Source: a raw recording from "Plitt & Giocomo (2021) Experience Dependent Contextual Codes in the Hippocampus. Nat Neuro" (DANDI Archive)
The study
Head-fixed mice ran virtual-reality linear tracks whose appearance could be blended between two extremes, while hippocampal CA1 was imaged by two-photon microscopy through an implanted cannula. It asks how prior experience shapes the way CA1 represents position and context. 'Rare morph' mice trained largely on the extremes; 'frequent morph' mice saw all blends equally often.

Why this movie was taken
It is one of many recordings in that collection, not chosen for what it shows, and may be uneventful. Awake male mouse R5 (CaMKII-cre hemizygous), rare morph group; session labelled TwoTower_foraging. Excitatory neurons of the CA1 pyramidal layer express GCaMP6f (from AAV1-CAG-FLEX-GCaMP6f), which brightens as calcium rises when a neuron fires. Left: fluorescence. Right: same field, rise above each pixel's median in this clip, divided by local noise; active cells are bright spots, fine speckle is noise. No aligned behaviour record, so position, running, licking and reward are unknown. 140 frames, 0 to 44.95 s of clip time, about 0.32 s apart, from late in the recording. Five raw frames averaged per frame, pixels binned 2x2, rigidly aligned, smoothed over neighbouring frames: brief events are blurred. Contrast fixed; scale not recorded; may be rotated or mirrored.

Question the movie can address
Which cells in this field change in calcium signal, when, where, and with what relation to one another?

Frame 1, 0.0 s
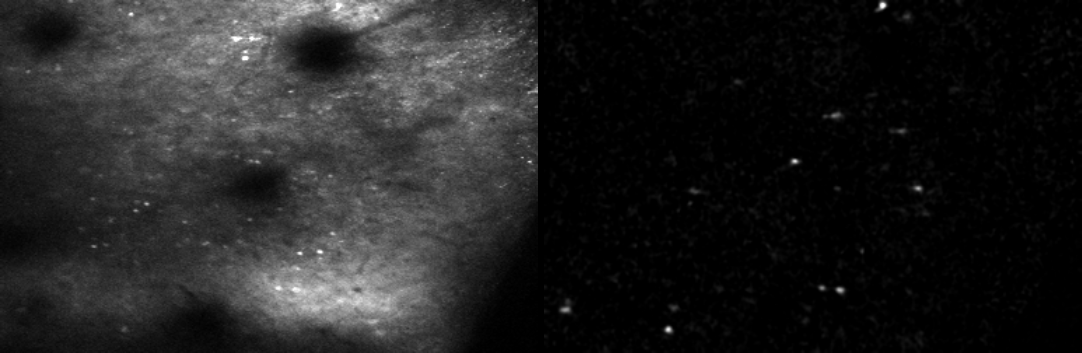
CA1 pyramidal neurons sit in a densely packed sheet, and here the excitatory ones carry GCaMP6f. Bursts of action potentials open voltage-gated calcium channels, and the indicator brightens within tens to hundreds of milliseconds, then fades over roughly a second as calcium is pumped out and unbinds. In other work, many of these cells act as place cells: input from CA3 and entorhinal cortex excites each one at particular positions, while local inhibition keeps most of the population silent. The study asks how experience shapes that code. Without a behaviour record, this clip can show only which cells are active and when.

At the start, activity is sparse. About a dozen small sites stand above their own median, scattered among a mostly quiet population, with no wave or field-wide rise. Several are compact enough to be single somata; the elongated or paired ones may be adjacent cells, or a soma with part of a dendrite. Their calcium is already raised, so their onsets are unknown. The hazy baseline probably combines packed somata and neuropil, and the rounded dark gaps are probably blood vessels or their shadows. Bright points in the raw fluorescence need not be firing, since strong expression or high resting calcium would look similar.

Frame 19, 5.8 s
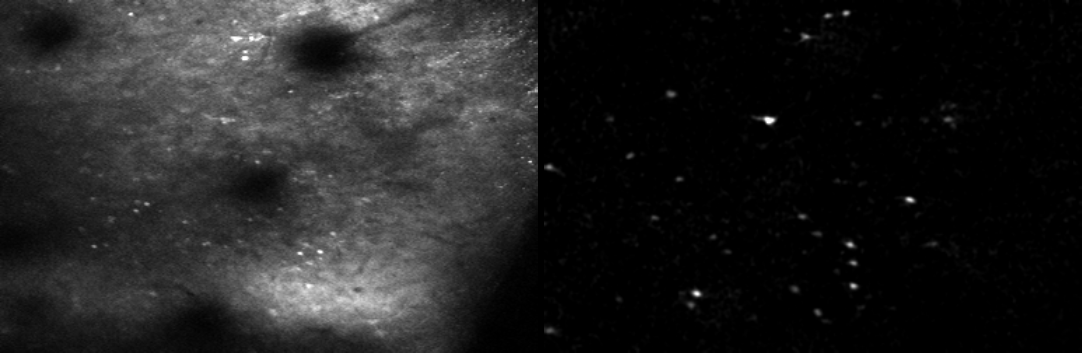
The active population turns over almost completely: different pyramidal neurons fire in succession while most stay quiet. The cell near the centre and one of a lower pair were still rising at 0 s; both peak near 1 s, dim by 1.9 s and are lost by 2.9 s. Other cells brighten at about 1.9 s, and a small group near the lower middle follows at 3.9 to 4.9 s. Within that group one neuron stays bright while its neighbour fades and another between them comes on, so adjacent cells keep separate timing. By 5.8 s a strong transient has appeared higher up, with a thin extension that may be its dendrite.

Each rise probably reports a short burst, its decay set by calcium clearance and GCaMP6f unbinding, so firing ends before the signal does. Activity jumps between scattered cells, arguing against a spreading wave. Place cells activated in turn during running would look like this, but so would other sparse firing; repeated sequences tied to position would be needed to tell.

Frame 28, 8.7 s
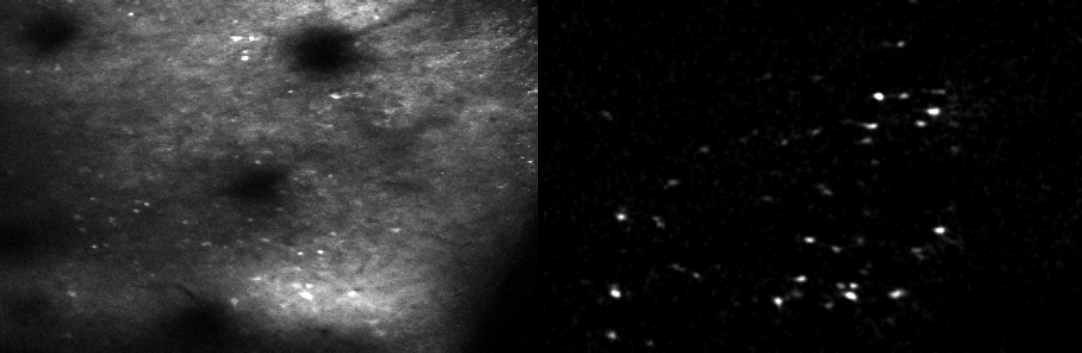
CA1 first passes activity through small, partly overlapping groups of pyramidal neurons, then recruits a broader set near the end. The strong upper cell of 5.8 s decays by about 7 s. By 6.5 s another upper cell and a row of lower-middle neurons have brightened. The row's two inner members are gone by about 7.8 s while its ends last longer, and a neuron just below one end rises from 7.1 s and stays bright, so even neighbours keep separate timing. The upper cell dims near 7.8 s and brightens again by 8.4 s, which suggests two bursts rather than one long decay.

Between 7.8 and 8.7 s, scattered cells on both sides of the field rise within about a second while many others stay dark. Shared excitatory drive or a brief easing of inhibition could do this, as could chance overlap of separately tuned cells; slight brain motion may add faint signals. Thin extensions on several cells run nearly parallel, so the earlier dendrite reading is less secure: scan-direction motion could also draw them out.

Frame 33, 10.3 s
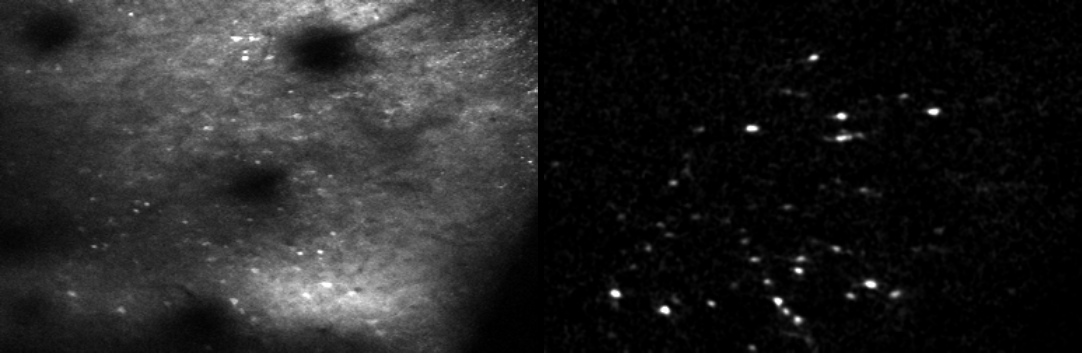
CA1 hands activity from the broad group of 8.7 s to a partly new set of pyramidal neurons, with staggered rather than simultaneous onsets. One upper cell and the neuron toward the lower right fade by about 9.7 to 10.0 s, while another upper cell and one at the lower left stay bright throughout, probably through repeated or longer bursts. These unequal durations fit separately driven cells better than one brief shared burst, though a common trigger remains possible.

New upper neurons rise from 9.4 s, followed by others near 10.0 and 10.3 s. In the lower middle, one cell climbs from 9.1 s to its brightest near 10.0 s as two beside it dim, and another takes over from an immediate neighbour. Nearby, two spots join an already bright cell between 9.4 and 10.0 s, apparently in order along a short line. They are probably adjacent somata, since dendritic spread should be faster; a single pass cannot establish a repeating sequence.

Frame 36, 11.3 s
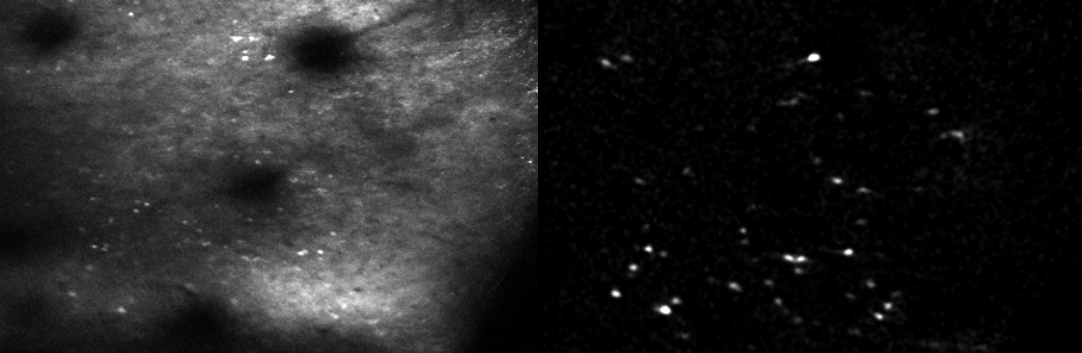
CA1 replaces most of its upper active group while recruiting new neurons lower in the field, and activity reaches its highest level so far, with about 30 sites active at 10.7 s. The diffuse signal between cells has also risen, by about 3% since 8.1 s in every part of the field, so neuropil activity probably climbs with the somata. Four upper neurons fade over about a second, as expected if their firing stopped and calcium is being cleared. One near the large vessel instead grows stronger and is also visibly brighter in raw fluorescence, so it probably kept firing. Of two mid-field neighbours, one is bright by 10.7 s and fading by 11.3 s, while the other brightens by 11.0 s and holds.

In the lower middle, one cell joins a still-bright neighbour by 11.3 s as the cell beneath dims; another replaces its immediate neighbour between 10.3 and 11.0 s. These changes run in different directions while other cells stay put, so brain motion is an unlikely cause. In the short line of spots, the middle one fades first, by 10.7 s, which supports separate somata rather than one structure. Two lower-left neurons remain bright as others near them join, probably reflecting continued bursts.

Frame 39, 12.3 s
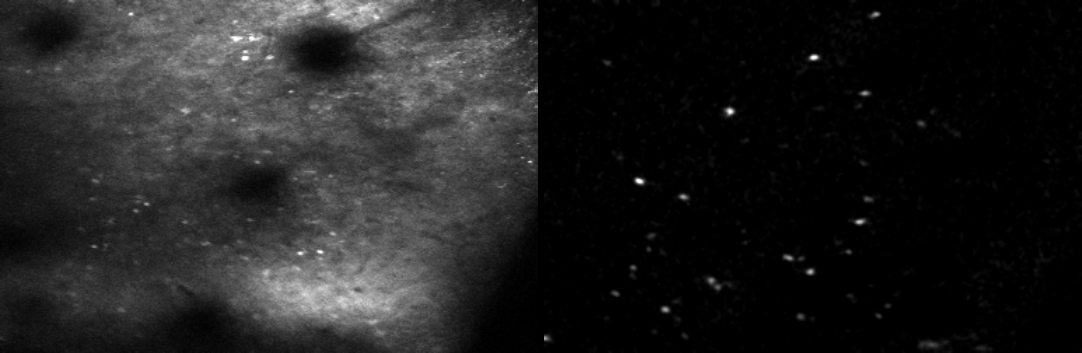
CA1's lower active group winds down while a smaller, widely scattered set of neurons takes over. The long-active lower-left cells dim together between 11.6 and 12.3 s, as does the pair in the lower middle, whose right member fades first. The cell near the large vessel stays bright to 12.0 s and is only slightly weaker at 12.3 s, so its firing has probably just eased.

New neurons rise in turn. One left of centre climbs from 11.3 s and is strong by 12.0 s; another above it follows about 0.3 s later with much the same time course, and both become visible in raw fluorescence and hold to 12.3 s. Each rise takes about 0.6 s, as a burst of spikes would give once blurred by smoothing, so the pair suggests similar bursts with staggered onsets. In the lower middle, one cell brightens as its neighbour fades, and a third joins it by 12.3 s. The shared decline could reflect loss of common drive or returning inhibition, but the simultaneous onsets elsewhere argue against general suppression.

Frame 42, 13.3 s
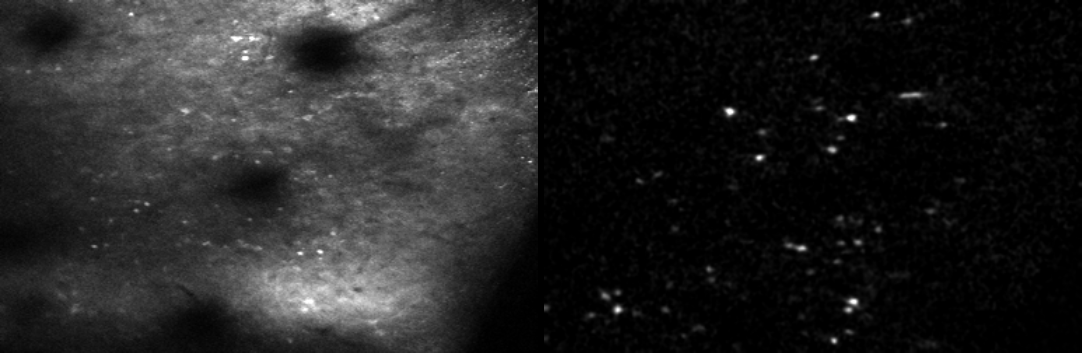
CA1 recruits a second broad set of pyramidal neurons, resembling the earlier recruitment that began near 8.7 s, while most of the 12.3 s group falls silent. The left-of-centre cell dims from 12.6 s and is nearly lost by 13.3 s, as expected once firing stops and calcium is cleared. The cell near the large vessel decays only to 12.9 s and then levels off, so a few more spikes may have followed. The upper cell to its left stays bright, probably through further spikes.

The new onsets are staggered. Neurons at the lower left and lower middle appear faintly at 12.6 s and are strong by 12.9 s; the lower-middle cell also brightens in raw fluorescence. Three cells higher up emerge at 12.9 s and peak so far at 13.3 s. Rises in distant places within a second suggest shared drive or eased inhibition, though chance overlap remains possible. Nearby, one active pair is replaced by immediate neighbours while a cell below fades in place, so sideways brain motion alone cannot explain the turnover. The diffuse signal rises about 3% across the field at the same time, more like neuropil activity than a focus change, because inactive structures stay just as sharp. An elongated upper streak along the scan line could still be brief motion.

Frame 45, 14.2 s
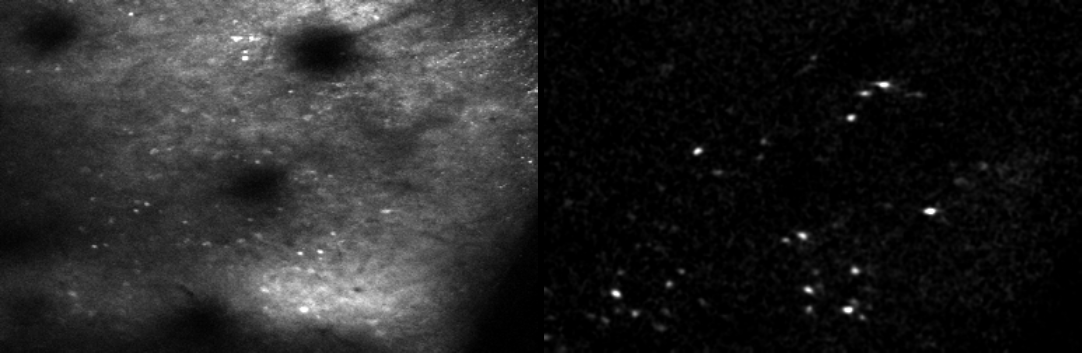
CA1 lets the broad group of 13.3 s decay unevenly while new pyramidal neurons take over. One right-of-centre neuron goes from barely visible to bright by 13.6 s, then stays high through 14.2 s and shows in raw fluorescence, probably reflecting a strong burst or continued spiking. Short oblique extensions around it at 13.6 to 13.9 s do not all follow the scan line, so some may be dendrites. The diffuse rise nearby could be out-of-focus processes or a slight focus change.

Of the upper neurons, the leftmost fades within about 0.6 s, while the brightest holds to 13.9 s before easing. The upper streak stays in place and fades by 14.2 s, so it now looks more like a transient in an elongated structure than brief motion. Beside it, two cells rise together from 13.9 s. In the lower middle and lower left, activity again passes between immediate neighbours, consistent with separately tuned inputs.

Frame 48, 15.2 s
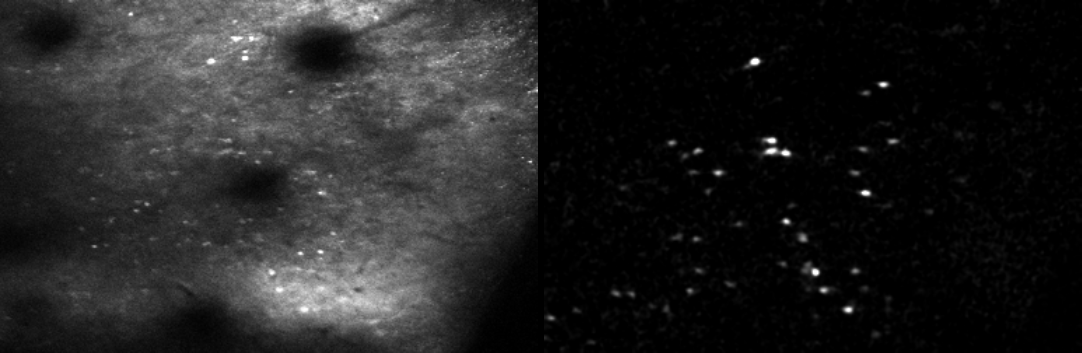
CA1 recruits a third broad set of pyramidal neurons, about two seconds after the 13.3 s group. Three tightly packed sites beside the mid-field vessel brighten nearly together: one is faintly active at 14.2 to 14.6 s, all are visible by 14.9 s and strong at 15.2 s. Unlike the alternating neighbours seen earlier, these cells probably share excitatory input or a release from inhibition. Direct excitation between them is less likely, because recurrent connections are sparse in CA1.

Farther up, one neuron goes from faint to bright within about 0.3 s and shows in raw fluorescence, suggesting a strong burst. Another, right of the vessel, rises from 14.6 s and holds from 14.9 s.

The strong right-of-centre neuron decays over about a second, so its firing has probably stopped, and the diffuse rise near it disappears too. The upper pair that rose together separates, the left member fading sooner. Similar onset therefore does not mean equal firing duration.

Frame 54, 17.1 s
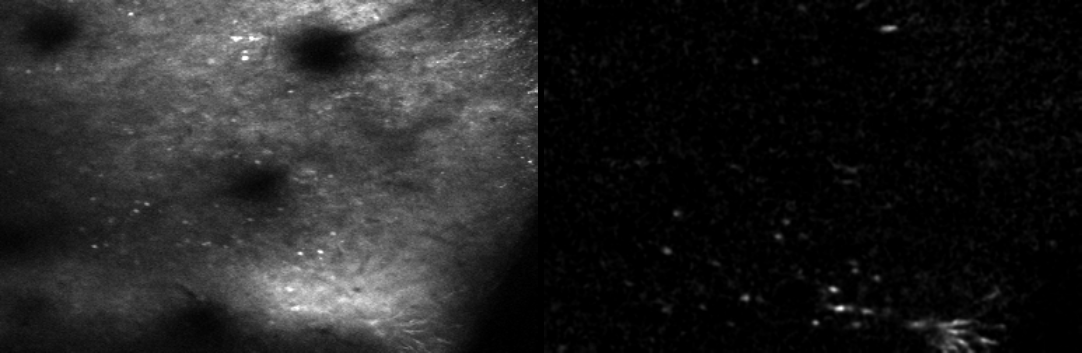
CA1 lets its third broad group collapse within about a second, leaving mostly lower neurons active. The three packed cells dim together from 15.8 s and are nearly lost by 16.5 s. Sharing both rise and decay strengthens the case for common drive. The strong upper cell stays bright to 15.8 s, then fades fast. Right of centre, nearby neurons take turns: one fades as a second brightens at 15.5 s, and a third peaks around 15.8 to 16.2 s. In the lower middle, new cells rise from 16.5 s and a neighbour below them is bright by 17.1 s.

At the lower right edge, a fine branching tree lights up from 15.5 to 16.2 s. A denser spray with a different branch pattern replaces it from 16.5 s and is strong by 17.1 s, also visible in raw fluorescence, beside a compact site that brightens with it. These are probably dendrites filling with calcium during strong events, perhaps in two neighbouring neurons whose trees happen to lie in the imaging plane here. Tissue moving in depth could also bring processes into focus, but inactive structures keep their sharpness throughout, so that is less likely.

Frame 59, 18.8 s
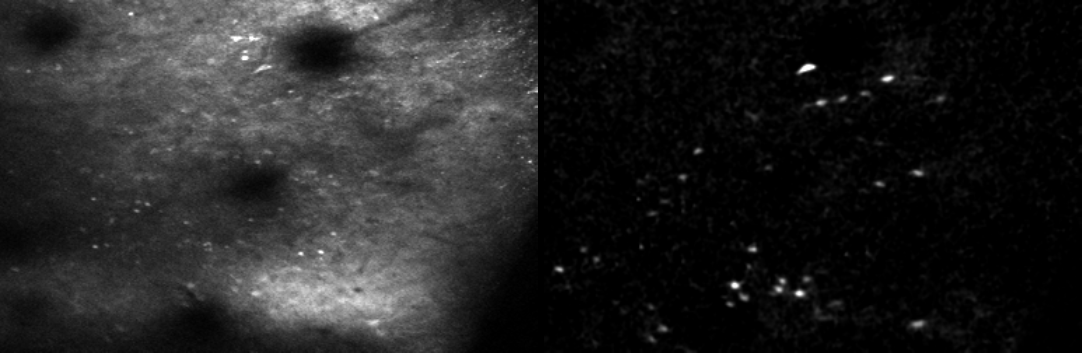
CA1 recruits another broad, scattered set of pyramidal neurons, while the branching event at the lower edge ends. The number of active cells has peaked near 10.7, 13.3, 15.5 and now 18.8 s, too few cycles to call a rhythm. A wedge-shaped cell beside the large vessel goes from faint at 17.8 s to very bright by 18.1 s and holds, also appearing in raw fluorescence. This suggests a strong burst filling its soma and perhaps a proximal dendrite. Below it, a row of sites emerges by 18.8 s.

Right of centre, two neurons switch on together by 18.4 s as three nearby sites fade. In the lower middle, a bright cell dims as its neighbour strengthens.

The spray's branches fade from 17.8 s, while the compact site where they converge is brightest near 18 s and declines more slowly through 18.8 s. Thin dendrites clear calcium faster than a soma because they hold less of it, so this order supports one neuron's soma and its calcium-filled dendrites, though continued somatic spiking would also prolong the signal.

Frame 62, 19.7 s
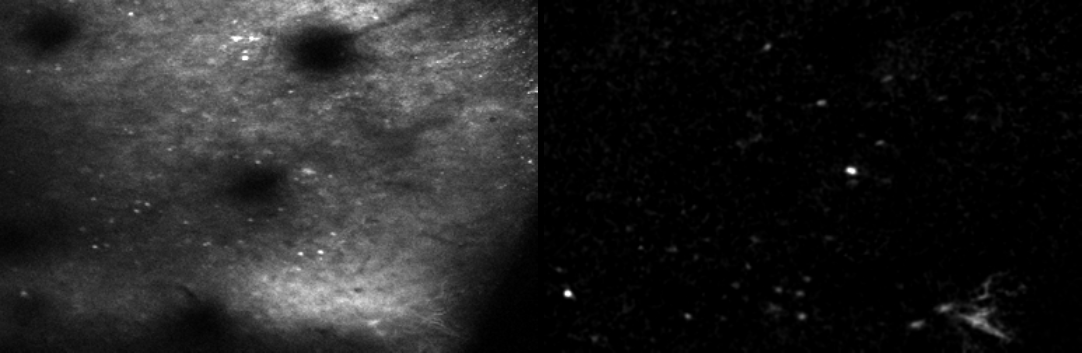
CA1's broad group collapses within a second as a few pyramidal neurons take over and branching activity returns at the lower right. The wedge-shaped cell dims sharply by 19.4 s and is almost gone by 19.7 s, so its firing has probably stopped. In the row beneath it, one neuron peaks at 19.1 to 19.4 s while the others dim, so the row is not one unit. A cell right of the mid-field vessel jumps to bright by 19.4 s and strengthens in raw fluorescence too, suggesting a strong burst. A lower-left neuron comes on almost with it, bright by 19.4 s and stronger at 19.7 s.

The new spray begins as haze at 19.1 s and is densely branched by 19.7 s. Its branches follow a different pattern and converge on a different compact site, which brightens from 19.4 s while the site of the earlier spray keeps fading. A neighbouring neuron has therefore probably filled its own dendrites with calcium. A dense spray has twice grown as broad activity collapsed, so a network-state change could favour such events, but two cases could be chance. Repeated depth movement should bring back the same branches, and these differ.

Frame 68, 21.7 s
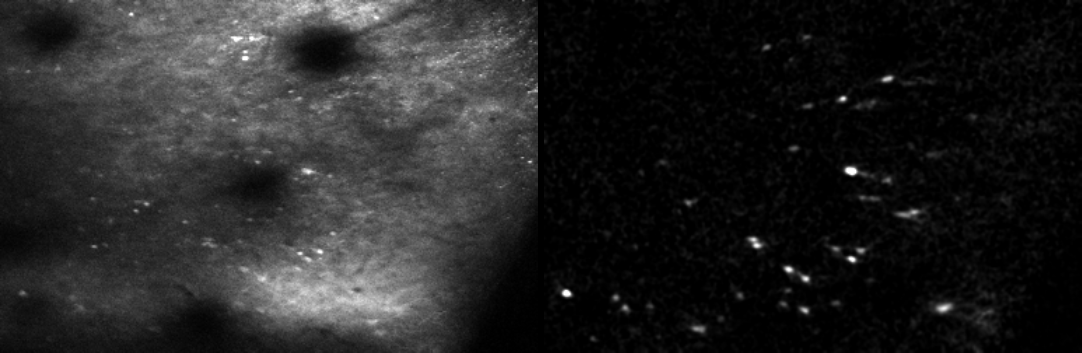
CA1 falls almost silent for about half a second, then recruits a broad set of pyramidal neurons. The cell right of the mid-field vessel fades to near nothing by 20.4 to 20.7 s, and the lower-left cell dims strongly. Both brighten again in place at 21.0 s and are strong by 21.3 s, suggesting a second burst in each. Around them, lower-middle pairs, a right-of-centre cluster and upper cells climb together through 21.7 s, some also visible in raw fluorescence.

Such a shared pause and return could reflect a wave of inhibition followed by common excitation. The diffuse signal between cells follows, falling about 2% by 20.7 s and recovering by 21.7 s, as it would if neuropil input changed too. Inactive structures stay sharp through the silence, so a focus shift is an unlikely cause.

One neuron escapes the pause. The spray's branches fade from about 20 s, but the compact site they converge on keeps brightening, peaks near 21.3 to 21.7 s and outlasts them. Slower clearance in the soma, or continued spiking there, would give this order and favours one cell's soma and dendrites.

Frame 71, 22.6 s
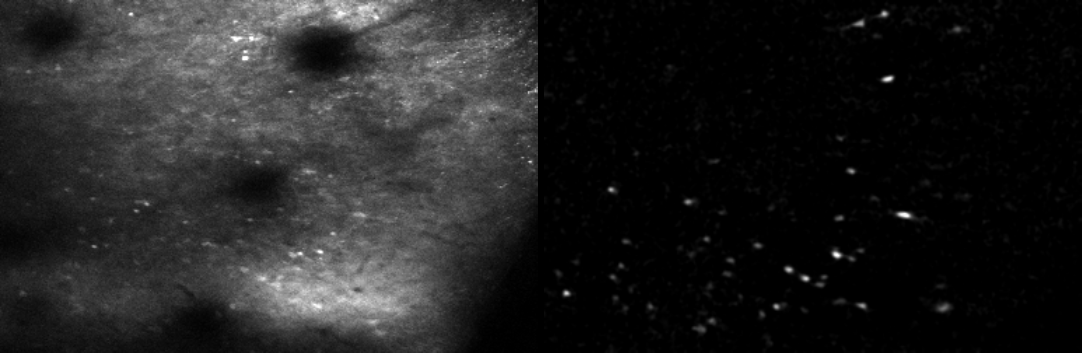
CA1 lets the broad group of 21.7 s wind down unevenly as replacement neurons start before the old ones finish, so no silent gap forms this time. The cell right of the mid-field vessel and the lower-left cell hold to about 22.0 to 22.3 s, then drop by 22.6 s, as expected when spiking stops and calcium is cleared. A left-of-centre neuron is bright only at 22.0 and 22.3 s, suggesting a short burst.

In the lower-middle cluster, a fourth neuron emerges among three active ones at 22.0 s and becomes the brightest by 22.6 s as they fade. Just below it, a pair dims together while two fainter neighbours appear beside it. The right-of-centre cell strengthens as the site touching it disappears, and a new pair rises near the upper edge. These opposite changes fit separately timed inputs, with inhibition perhaps limiting overlap; a global signal dip cannot explain them.

The spray is gone by 22.3 s and does not return as this group declines, weakening the inverse relation I proposed.

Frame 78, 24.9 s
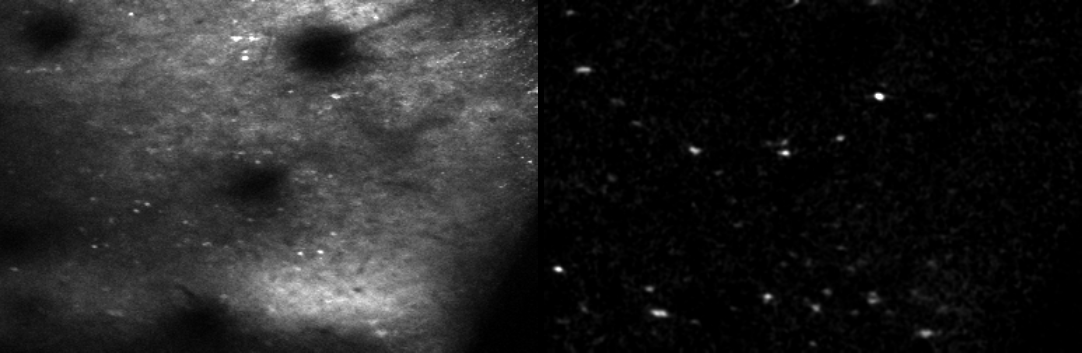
CA1 again drops one active group within about a second and builds a smaller, scattered one. The elongated right-of-centre neuron fades by 23.3 s. Two cells beside it, one newly risen at 23.0 s, stay strong to 23.3 s and are lost by 23.9 s, as if their firing stopped close together. An upper-left neuron bridges the gap, bright from 23.3 to 23.9 s, and a far-left one stays bright from 23.9 s, so the quieting is not universal. New activity follows: a cell below the large vessel is strong from 24.6 s and shows in raw fluorescence, and a pair above the mid-field vessel emerges faintly at 24.6 s, its lower member bright by 24.9 s.

A third dense spray appears faintly at 23.3 s, peaks near 23.6 to 23.9 s and fades by 24.9 s. It converges on yet another compact site, close to the first, which brightens with the branches and outlasts them. Neighbouring neurons at this edge have therefore probably each filled soma and dendrites in turn. In hippocampal neurons, slow events of this global kind have been read as dendritic calcium plateaus (PMC13475495), though a long burst of backpropagating spikes could look alike. Separate trees at separate sites make depth movement a weak explanation.

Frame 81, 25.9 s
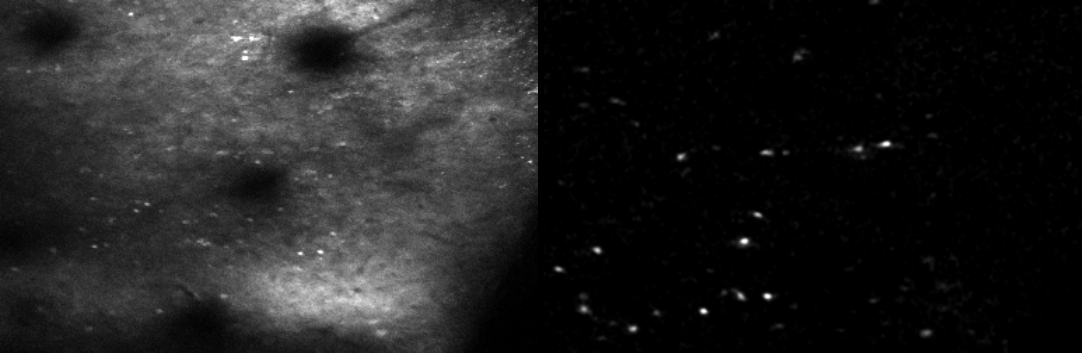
CA1 swaps much of its active set within about a second, and the new neurons start while the old ones are still fading, so no silent gap forms. The cell below the large vessel drops sharply after 25.2 s, and the upper-left neuron dims with it, as expected once spiking stops and calcium is cleared. Around 25.5 s new neurons emerge in several places: a right-of-centre pair, two cells below the mid-field vessel and others at the lower left. Several are strong by 25.9 s, so a common excitatory input may have recruited them.

Neighbours again trade places. Above the mid-field vessel, the lower cell of the pair peaks at 25.2 s and fades as the site beside it appears. Feedback inhibition, in which active pyramidal cells excite interneurons that silence others, could favour such handovers, but separate tuning would look the same. One lower-middle cell outlasts the exchange, bright from 25.2 s.

The spray does not regrow, and its compact site lingers weakly.

